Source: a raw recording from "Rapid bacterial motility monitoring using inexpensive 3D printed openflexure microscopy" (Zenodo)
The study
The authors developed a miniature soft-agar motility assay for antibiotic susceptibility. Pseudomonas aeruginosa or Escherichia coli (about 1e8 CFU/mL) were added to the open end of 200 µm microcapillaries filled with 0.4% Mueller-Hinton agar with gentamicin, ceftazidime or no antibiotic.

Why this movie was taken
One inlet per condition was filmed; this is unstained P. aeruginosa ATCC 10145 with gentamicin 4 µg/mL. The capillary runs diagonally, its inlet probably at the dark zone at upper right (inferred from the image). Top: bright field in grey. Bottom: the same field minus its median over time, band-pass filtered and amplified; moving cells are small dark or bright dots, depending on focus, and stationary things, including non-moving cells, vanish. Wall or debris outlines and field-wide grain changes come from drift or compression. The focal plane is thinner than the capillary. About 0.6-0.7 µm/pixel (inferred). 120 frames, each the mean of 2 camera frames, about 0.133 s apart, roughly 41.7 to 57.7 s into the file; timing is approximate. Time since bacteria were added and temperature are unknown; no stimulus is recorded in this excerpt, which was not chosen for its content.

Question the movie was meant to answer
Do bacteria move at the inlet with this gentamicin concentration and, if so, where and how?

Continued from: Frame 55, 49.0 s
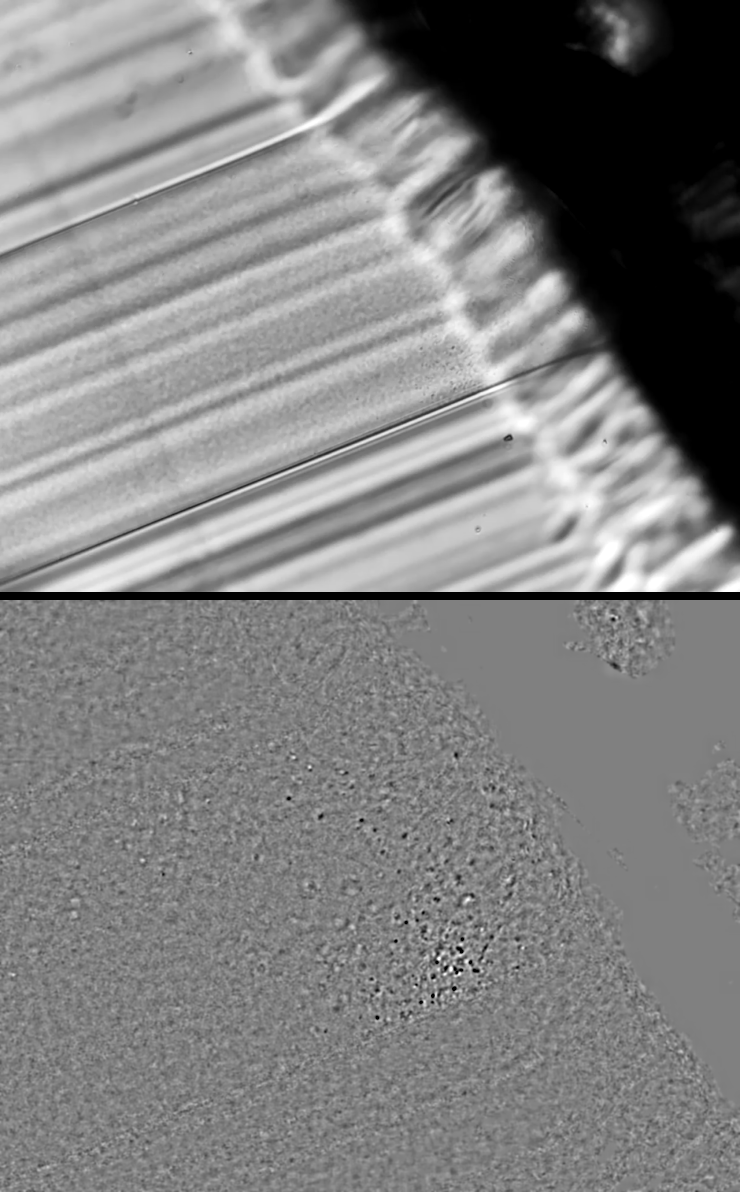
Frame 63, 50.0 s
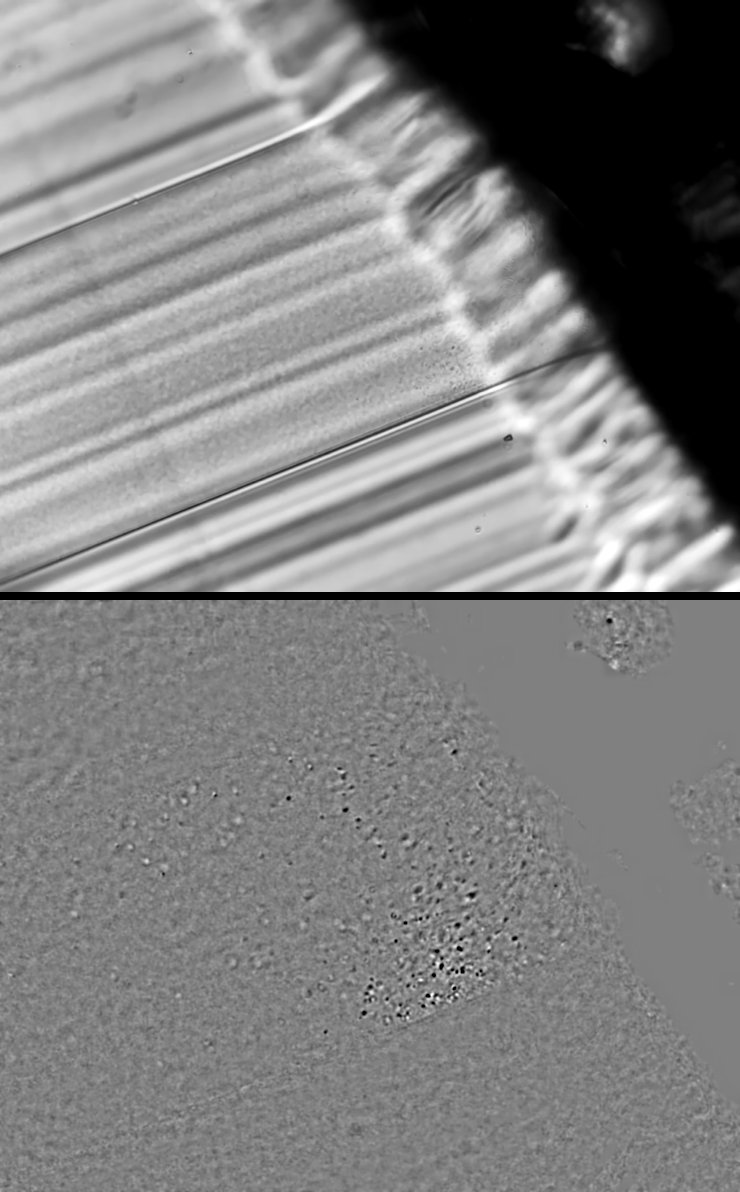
A second clear swimmer appears, this time in the sparse group. The cell beside the innermost one has held its place within a few µm since about 47.1 s. It now runs about 17 µm toward the inlet between 49.0 and 49.9 s, at roughly 18 µm/s, and stops. Its position can be followed in every frame, with a compression trail behind it. The innermost cell stays within about 1 µm, arguing against flow. A run through the pore network followed by trapping or a pause would fit, and shows that a cell that has been still can have a working motor.

The earlier swimmer on the crowd's inlet side is followed until 49.2 s, when it reaches another cell and is lost. Farther into the crowd a second, shorter streak appears from about 49.0 s, without a clear arrival point.

Most other cells remain local. The scatter appearing deeper at 50.0 s coincides with smoother compression grain, so it is not evidence of invasion. Gentamicin at 4 µg/mL has not silenced every motor in these cells.

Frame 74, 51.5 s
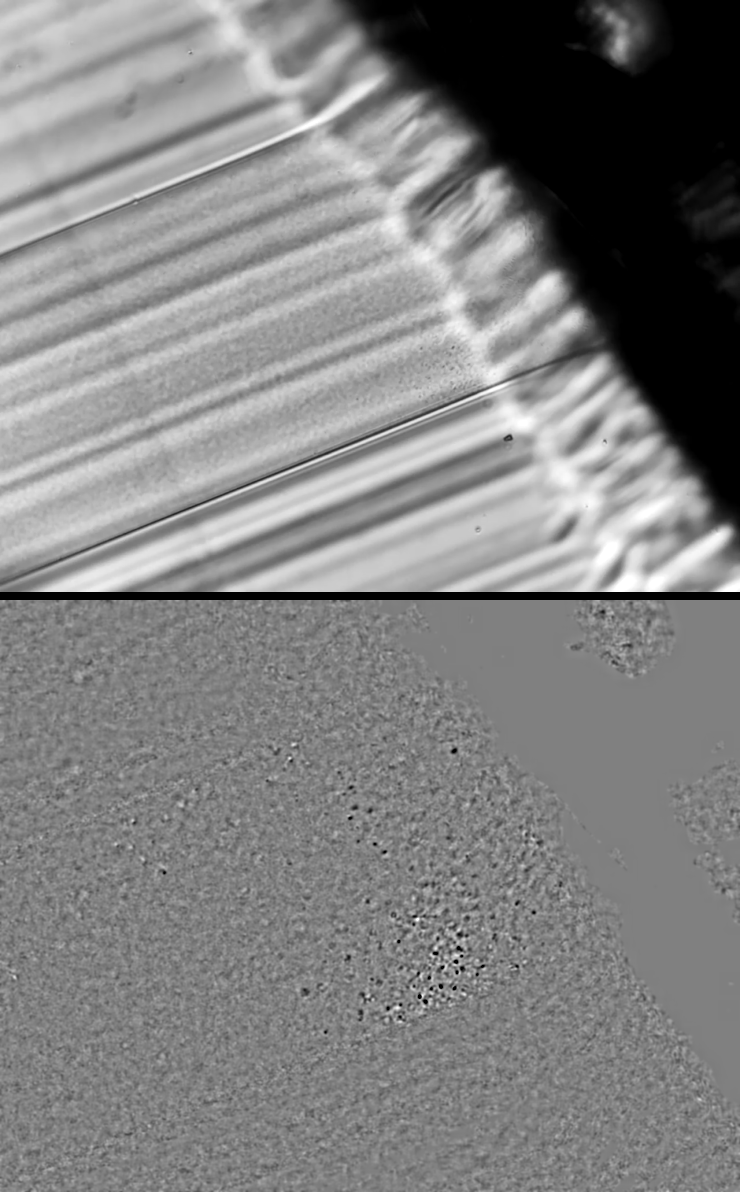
The innermost cell of the sparse group, which had kept its place since the start, now swims away. It moves about 6 µm toward the inlet and opposite wall between 50.0 and 50.4 s and pauses. It then turns sharply and runs about 13 µm deeper into the lumen by 51.1 s, at roughly 24 µm/s, before fading. A cell that stays within a few µm for 8 s and then makes two runs joined by a turn was held, not paralysed. In other work *P. aeruginosa* trapped in agar pores reorients and escapes in this manner after waits that can last tens of seconds [PMC13188907].

At the crowd's inlet side another cell glides inward along the capillary, covering about 15 µm from 50.3 to 51.5 s in a straight line at 12-13 µm/s. Diffusion would carry either cell only 1-2 µm.

Most others remain local. Four or five cells in the sparse group, including the one that ran at 49.0-49.9 s, stay within about 2-5 µm. At the crowd's inward edge, a cell sharpens around 51.0-51.2 s where fainter spots already lay, probably by changing depth. Much of the deeper scatter fades by 50.8 s as the compression grain roughens, but at least one cell there holds position. The crowd has not spread.

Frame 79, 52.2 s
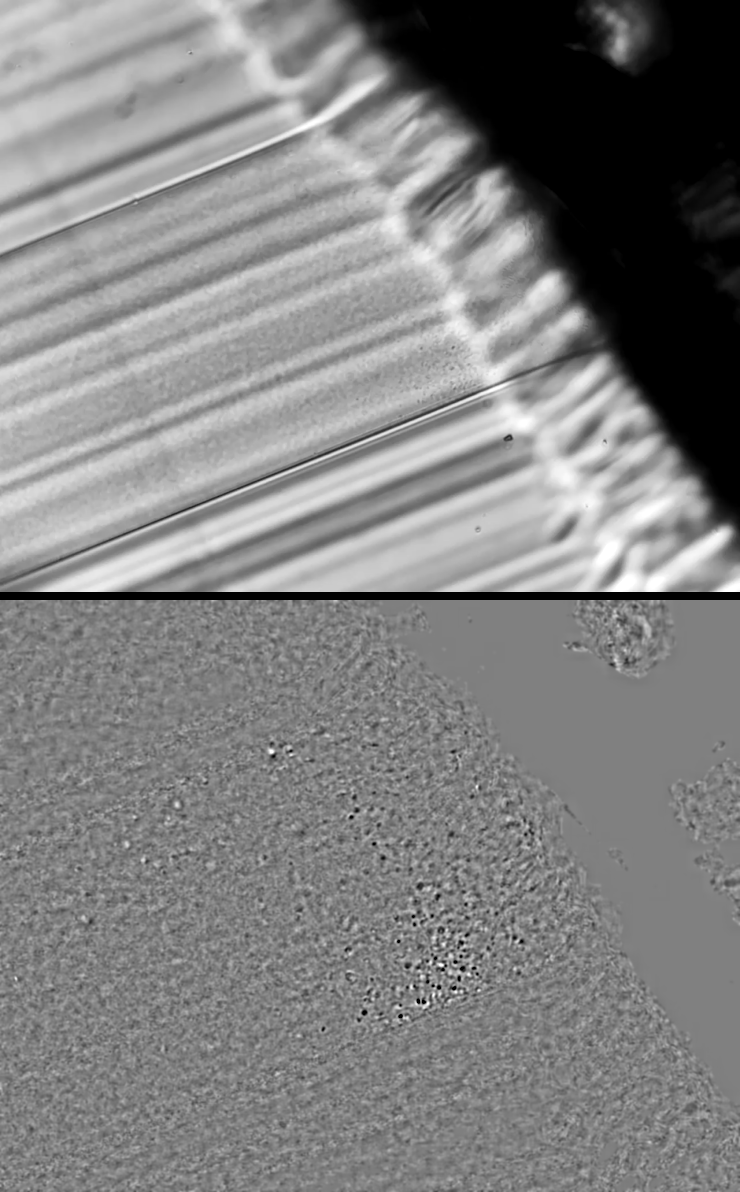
The cell gliding inward on the crowd's inlet side finishes its run at about 51.8 s, and at least one other cell moves in the same period. A blurred cell at the crowd's inward edge shifts about 6 µm toward the opposite wall between 51.5 and 52.1 s, slower than a typical swimmer but well beyond diffusion. A second cell on the inlet side probably makes an 8 µm dash between 51.5 and 51.9 s, drawn out as an elongated trace; compression leaves a trail behind it, so its speed is uncertain. These movements point in different directions, which fits individual motors rather than flow.

Most cells do not travel. In the sparse group, the three clearest cells stay within about 1-3 µm, as does a cell just beyond the crowd's inner edge beside the side wall. Typical swimming would carry them roughly 15-35 µm.

Several cells lose contrast in place, including a dark cell deeper in the lumen and one on the inlet side of the sparse group. Meanwhile one just inside the opposite wall brightens at 52.1-52.2 s beside fainter spots already there. Rods drifting through the focal plane would explain this, and the picture refresh at 52.1 s probably contributes. The crowd does not advance.

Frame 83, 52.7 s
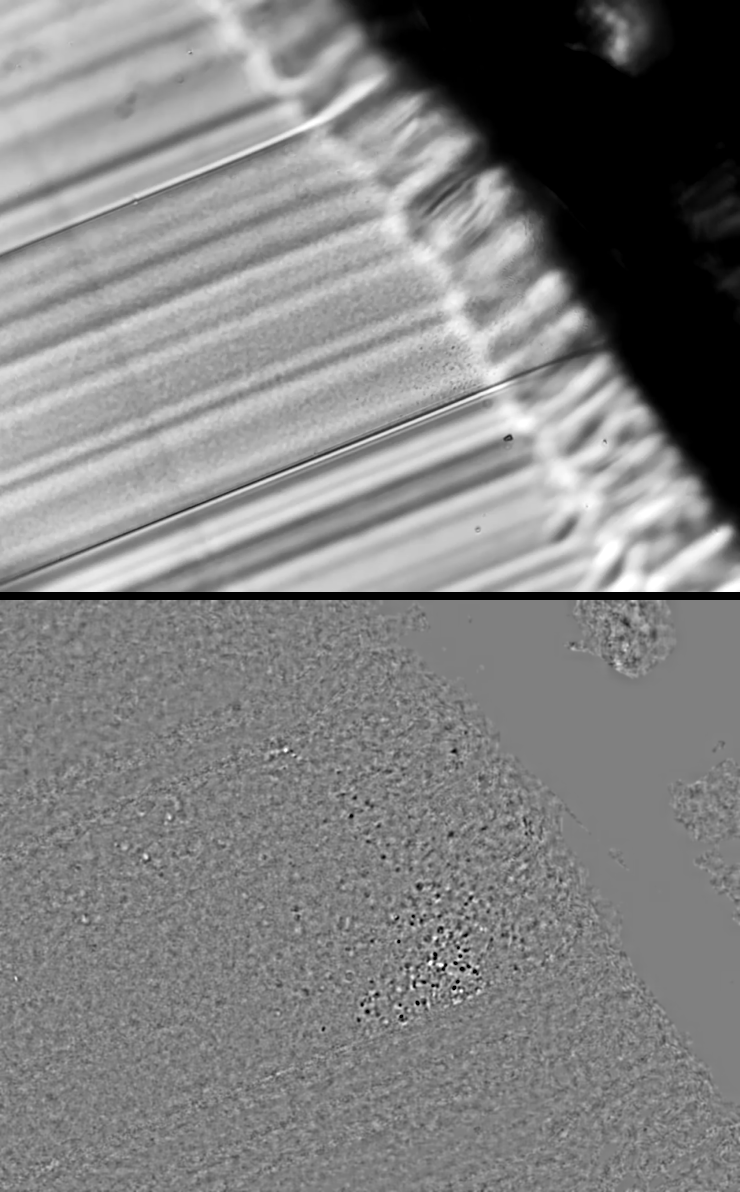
The inlet cells make no traceable run over this 0.5 s. The clearest sparse-group cells hold position to within about 1 µm, as does the isolated cell beyond the crowd beside the side wall, whereas typical free swimming would carry them roughly 10-25 µm. Diffusion alone predicts less than a micrometre, so this short interval argues against swimming in these cells but cannot tell a trapped or paused swimmer from one whose motor has failed. One sparse-group cell that had been still smears and fades from 52.3 s, which could be the start of a movement or a change of depth.

Two cells on the inlet side of the sparse group darken by about 52.5 s and then stay put. One sharpens where a fainter spot already lay, probably by entering focus. The crowd's inner tip rearranges by a few µm without advancing, as loosely held rods jostling or tilting would.

The spot that brightened near the opposite wall fades in place by 52.5 s while a neighbour about 8 µm along the wall persists, so reading it as a cell changing depth is now less secure; wall drift could produce it. Gentamicin and gel trapping remain unseparated.

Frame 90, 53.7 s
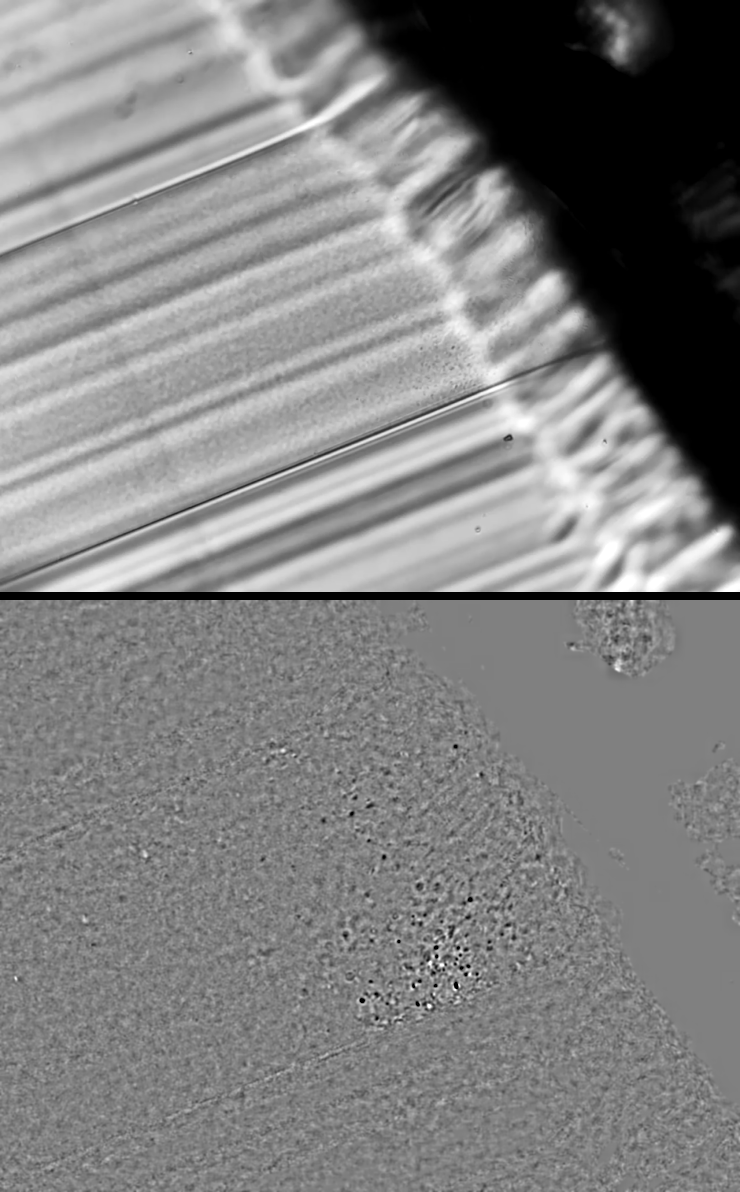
One cell at the inner edge of the sparse group swims deeper into the lumen, while most others jostle or stay put. It is visible beside a steady cell from about 53.0 s, sets off at 53.3 s, and by 53.7 s lies about 12 µm away, moving at roughly 30 µm/s through intermediate positions in each frame. Diffusion would carry it about 1 µm. That speed is about the usual value for *P. aeruginosa* in liquid [PMC13188907], so this motor seems little impaired. It passes over a fainter cell already lying on its path. It may be the cell that ran toward the inlet near 49.5 s, since it starts close to where that one came to rest, but the link between them is broken.

The group's steady cells stay within about 1-2 µm, as does one nearer the inlet, so flow is unlikely. In the crowd, a pair sharpens by 53.3 s and stays put. The long-steady isolated cell beyond the crowd is no longer visible at 53.7 s, with no track, and may have changed depth. The crowd does not advance.

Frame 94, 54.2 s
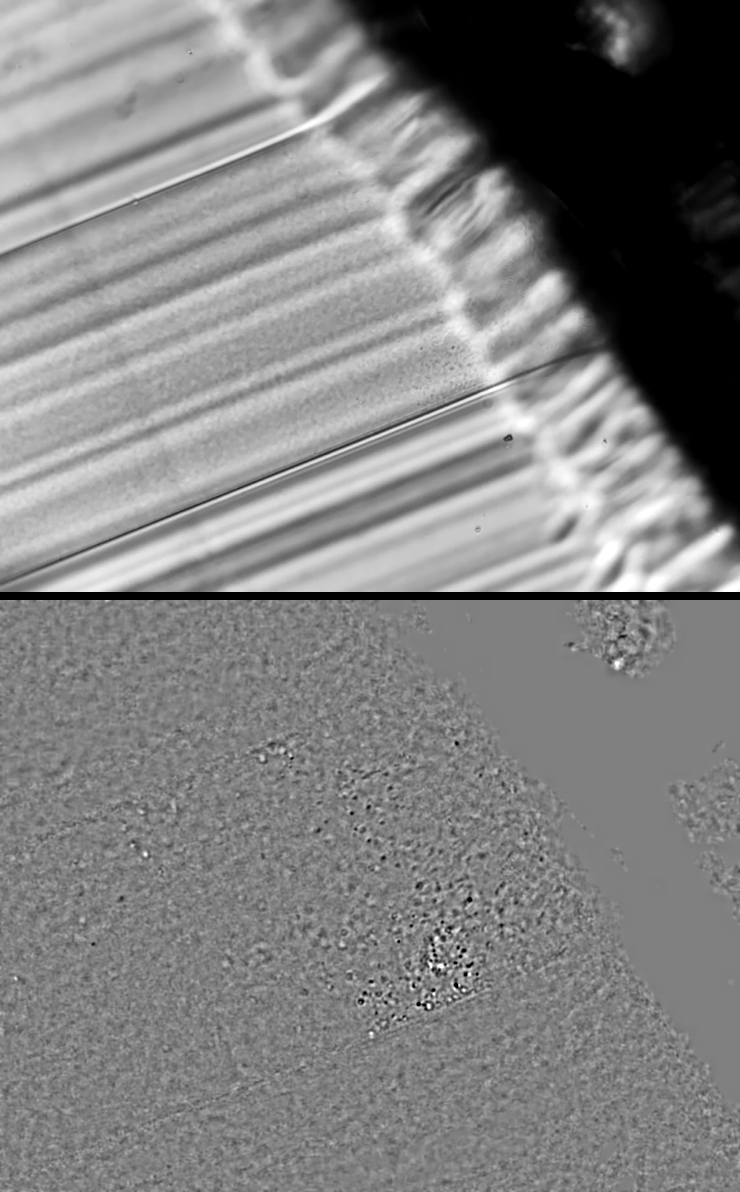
The cell swimming deeper from the sparse group finishes its run. It covers a further 6-7 µm between 53.7 and about 54.1 s and then barely shifts, after some 20 µm in about a second. Two neighbours stay within about 1 µm, so flow is unlikely. An abrupt stop after a fast run is what lodging in a gel pore, or a pause of the motor, would produce; the frames do not show which.

Most other inlet cells remain held over this 0.5 s. Beyond the crowd beside the side wall, a cell is visible at 53.8-53.9 s and then fades in place, so the loss noted at 53.7 s may have been only a change of depth. The crowd's inner tip does not advance. The deeper scatter sharpens as the compression grain smooths at 54.1 s, and two cells there were already in place, so this is not invasion.

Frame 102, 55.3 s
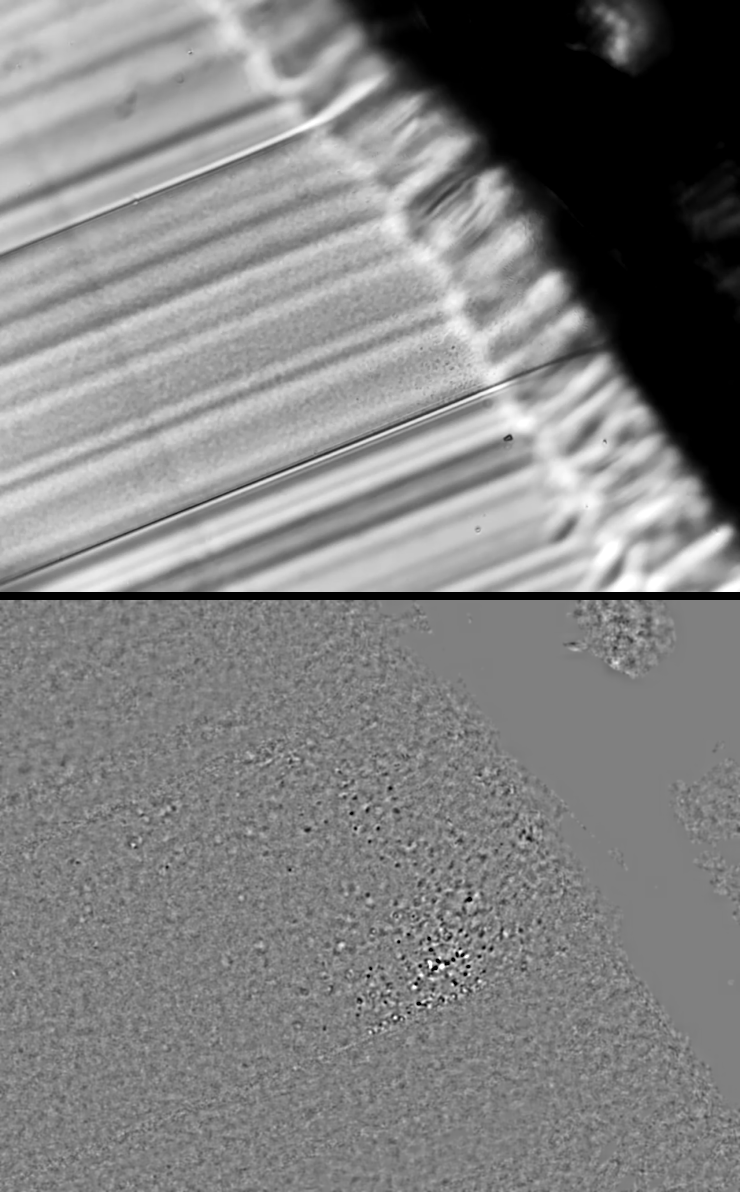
One cell on the crowd's inlet side moves inward during this 1.1 s, while most others stay held or jostling. It covers about 12 µm at roughly 11 µm/s, fading partway, and joins the crowd. That is several times the 1-2 µm diffusion allows, but slower than a free swimmer, as expected for a cell picking its way through pores or one with a weakened motor.

In the sparse group, two clear cells stay within about 1-3 µm from 54.9 s onward, and a dark cell on the inlet side of the crowd barely shifts throughout; typical swimming would carry them roughly 20-55 µm. Cells that keep their places this well while another travels argue against flow.

Two dark cells become distinct deeper than the sparse group by about 54.9 s, then stay within about 1 µm. With no approach path, they may have risen into focus or swum in and stopped. Another sparse-group cell and one nearer the inlet lose contrast in place, as expected if rods tilt or leave the focal plane.

The spots by the opposite wall and some deeper ones weaken as the compression grain changes, so they do not show departure. The crowd does not advance.

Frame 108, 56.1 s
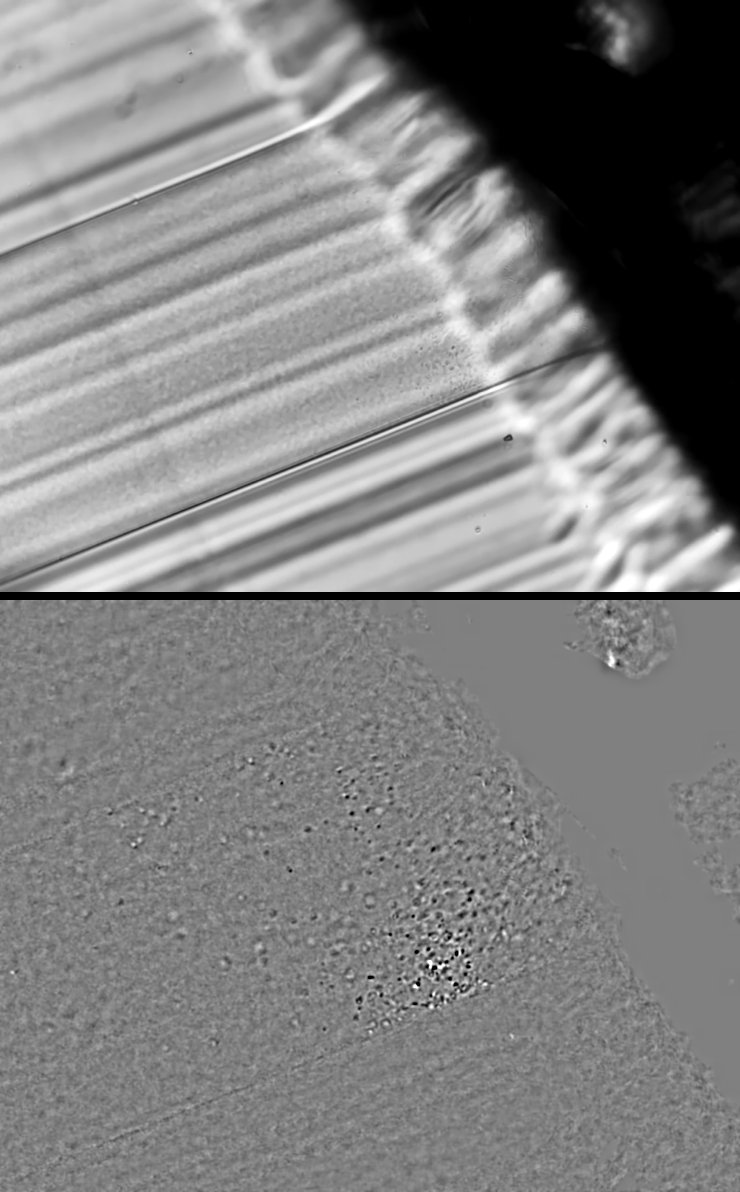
The inlet cells make no clear run over this 0.8 s, and most look held or passively jostling. The two dark cells that became distinct deeper than the sparse group have now kept their places to within about 1 µm for some 1.2 s. If they swam in, they have since paused or lodged in gel pores. The clearest sparse-group cells and a dark cell on the inlet side of the crowd also stay within about 1-2 µm, whereas typical swimming would carry them roughly 15-40 µm. Free diffusion alone predicts about a micrometre, so this does not prove confinement. Cells here have earlier stayed still for seconds and then swum, so stillness over this interval does not show that a motor has failed.

Within the crowd, rods change contrast in place, probably by tilting or moving slightly in depth, and its edge does not advance. The deeper scatter and extra faint cells emerge at 56.1 s as the compression grain smooths, so they are not evidence of invasion. For the still cells, gentamicin-weakened motors and gel trapping remain unseparated.

